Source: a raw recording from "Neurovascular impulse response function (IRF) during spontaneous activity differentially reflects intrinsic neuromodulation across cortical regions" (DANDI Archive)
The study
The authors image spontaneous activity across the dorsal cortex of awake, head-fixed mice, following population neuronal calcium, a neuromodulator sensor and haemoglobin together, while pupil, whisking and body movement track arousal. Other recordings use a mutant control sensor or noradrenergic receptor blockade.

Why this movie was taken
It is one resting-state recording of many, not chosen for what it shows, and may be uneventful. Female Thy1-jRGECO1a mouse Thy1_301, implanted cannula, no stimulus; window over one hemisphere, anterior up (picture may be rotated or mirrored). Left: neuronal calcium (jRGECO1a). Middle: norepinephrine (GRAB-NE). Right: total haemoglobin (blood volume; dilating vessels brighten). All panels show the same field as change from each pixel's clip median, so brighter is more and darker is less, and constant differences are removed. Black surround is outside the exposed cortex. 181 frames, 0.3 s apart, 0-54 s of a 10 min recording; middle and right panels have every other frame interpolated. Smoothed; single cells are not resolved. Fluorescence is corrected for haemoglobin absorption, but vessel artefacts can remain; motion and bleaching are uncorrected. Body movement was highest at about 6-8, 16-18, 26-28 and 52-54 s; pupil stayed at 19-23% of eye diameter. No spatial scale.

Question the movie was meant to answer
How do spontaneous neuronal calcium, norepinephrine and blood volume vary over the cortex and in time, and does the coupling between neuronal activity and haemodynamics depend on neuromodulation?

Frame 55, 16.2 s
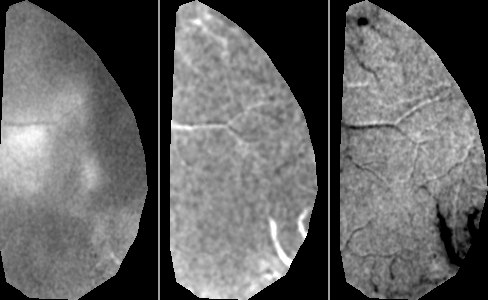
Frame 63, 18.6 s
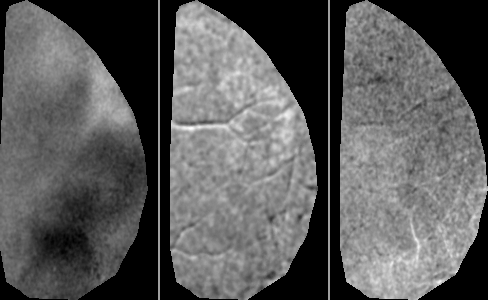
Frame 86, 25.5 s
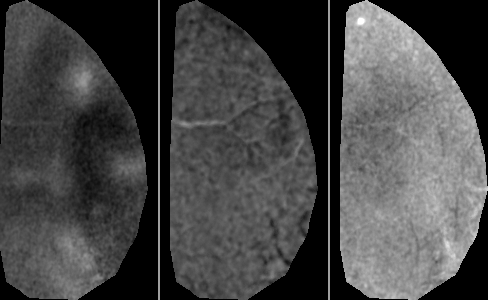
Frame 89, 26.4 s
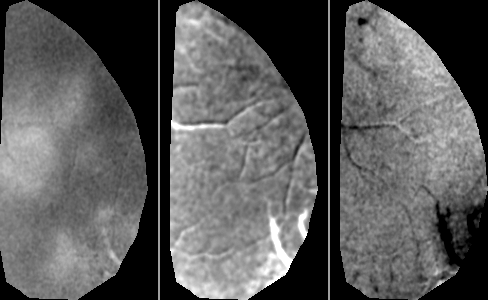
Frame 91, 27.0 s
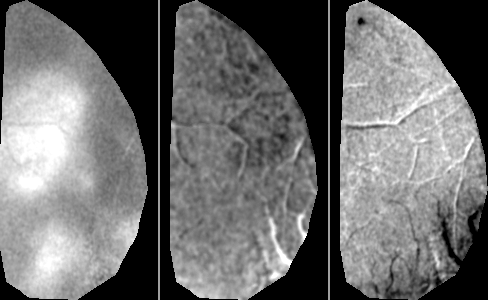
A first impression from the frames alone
The strongest neuronal burst gives a spatially tighter blood response, when GRAB-NE is high; a weaker burst gives a broad one, when GRAB-NE is low. Frames: at 16.8 s a moderate medial burst is accompanied by filling of tissue and fine vessels over medial, central, lateral and frontal cortex, while GRAB-NE is dark over the lateral rings. At 54.0 s calcium is stronger and wider, yet filling is concentrated in medial tissue and its branches, frontal tissue is slightly low, and GRAB-NE is raised even where blood rises. Established: norepinephrine can constrict vessels and has been proposed to sharpen functional hyperaemia. Inference: noradrenergic tone may suppress the diffuse, movement-linked dilation and leave the local one, so coupling would change in spatial extent rather than simply in size. This bears directly on the study question. Only two bouts are compared, each response is at a different phase, the clip ends before the last one finishes, and residual absorption biases GRAB-NE inversely to blood.

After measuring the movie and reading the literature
Narrower blood response was mostly a timing mismatch
Two bursts of brain activity seemed to give wide and narrow blood responses depending on norepinephrine, but compared at the same time after onset the two responses cover about the same area, and norepinephrine signal did not order the widths of the four bursts in the clip.

First, what is missing or came out against me. The needed test, many bouts matched for onset, calcium and movement with receptor blockade during movement, cannot be run on these clips. And the earliest part of the response does split with GRAB in 4 of 4 bouts.

The first reader compared a moderate calcium burst with wide blood filling and low GRAB-NE with a stronger burst, narrower filling and high GRAB-NE, and suggested norepinephrine narrows the response. The frames do differ: 64% of tissue above half maximum at 16.8 s, 40% at 54.0 s. But they lie about 0.75 and 1.65 s after calcium onset. At a matched 1.65 s both cover 40%, and with a pre-onset baseline removed the second is the wider, 43 against 33%. At 1.2 s the result depends on baseline: 50 against 34% raw, 40 against 41% corrected. The measure itself jumps by a median of 13 points between samples.

Across the four bouts at 1.65 s, width (23, 40, 21, 40%) and frontal change do not follow pre-onset GRAB (+0.70, -0.91, -1.14, +0.32). In four of four resting movies, GRAB before the response did not predict width at matched size. One event-based variant in mouse 306 did (-0.69, p 0.02, uncorrected), and concurrent GRAB did in mouse 335. Frontal-minus-medial blood volume follows medial calcium, with no added GRAB term in two of two movies. Wide filling also occurs at four times without a comparable medial burst.

Against this reading, at 0.75 s filling was broad in the two low-GRAB bouts (64, 50%) and nearly absent in the others (13, 13%). Two bouts contract and two widen. This is a possible timing effect in one mouse, with a one-in-six chance of that split.

The dark GRAB rings are a poor norepinephrine measure: they correlate -0.79 with haemoglobin, and the mutant sensor shows coupling of -0.41. Residual absorption is inferred.

Sampling every sixth frame, saturation and the clip's end could each contribute to the apparent contrast. Nearest in print, PMC10923894 proposes centre-surround shaping by norepinephrine without mapping it. The dataset abstract reports NE-dependent coupling; its paper was not found. These clips neither confirm nor contradict that. They show only that this comparison does not support a change in spatial width; cause and mechanism remain untested.

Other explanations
1. Norepinephrine sharpens or delays the response. For: the +0.75 s split in 4 of 4 bouts, lower raw frontal HbT in bout 4, one uncorrected event test (306). Against: widths converge by +1.65 s; no ordering by GRAB there; no prior-GRAB relation in 4 of 4 resting movies. About 12%, low power.
2. Residual haemoglobin absorption makes GRAB look low where blood is high. For: dark rings minus neighbouring tissue correlates -0.79 with HbT; mutant GRAB-HbT r -0.41 at zero lag versus -0.26 to -0.40 for real sensors. Against: whole-tissue correlation in the main movie is only -0.26 to -0.29, so not all GRAB change. About 80% for the dark rings; it does not explain HbT width. It may also affect the pre-onset GRAB difference, which I did not test.
3. Different calcium spread or timing between bouts. Wider calcium predicts wider blood, so it does not explain a narrow frame, but a more gradual calcium rise in bout 4 could explain the later start. Untested; about 10%.
4. Movement or vessel displacement alone. The lateral vessel darkens (-1.77 uM at 16.2 s), but tissue rises over three measured samples. About 3%.

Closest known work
Nearest opened: PMC10923894 (passages): two-photon barrel cortex; norepinephrine facilitates functional hyperaemia; discussion proposes NE vasoconstriction shapes a centre-surround response and says centre and surround were not mapped. Same idea, finer scale. What is left as new is only an untested widefield version; nothing established.
PMC12516802 (passages): review of the model that NE redistributes blood to active areas, citing Bekar 2012.
Bekar 2012 (PMC3519408, tried in a check, not in the open collection; known here only through those two).
PMC6893036 (passages): locomotion raises blood volume in limb somatosensory cortex, with no change or a slight reflectance increase in frontal cortex. Resembles the medial-high, frontal-low map at 54.0 s; it did not test norepinephrine in the passages read.
PMC11177117 (passages): widefield system with jRGECO1a, GRAB-ACh and haemoglobin, describing haemoglobin darkening and its correction.

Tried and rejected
Single-frame comparison: confounded by lag. Closer-lag comparison in my first report (17.4 s, +1.2 s, versus 54.0 s, +1.5 s) still mismatched by 0.3 s; replaced by interpolated matching. Calcium-peak events (7 to 11 per movie): width versus pre-GRAB 0.25, -0.27, -0.69 (p 0.02), 0.57, and width tracked mean HbT. Raw GRAB versus frontal-minus-medial HbT was -0.43 at zero lag and -0.30 at 1.2 s; after removing medial calcium it was -0.12 and -0.07.
The width measure does detect the visible case (64 versus 40%), but 31 to 36 strong-HbT frames per movie give low power.
Processing: the clip takes every sixth 10 Hz frame for GRAB and HbT without stated averaging, so heartbeat or breathing can alias into single broad frames; clip-median subtraction, 4-5% saturation and the clip's end 1.65 s into bout 4 also affect the comparison. These could contribute to the apparent width difference; not testable without the raw rate.

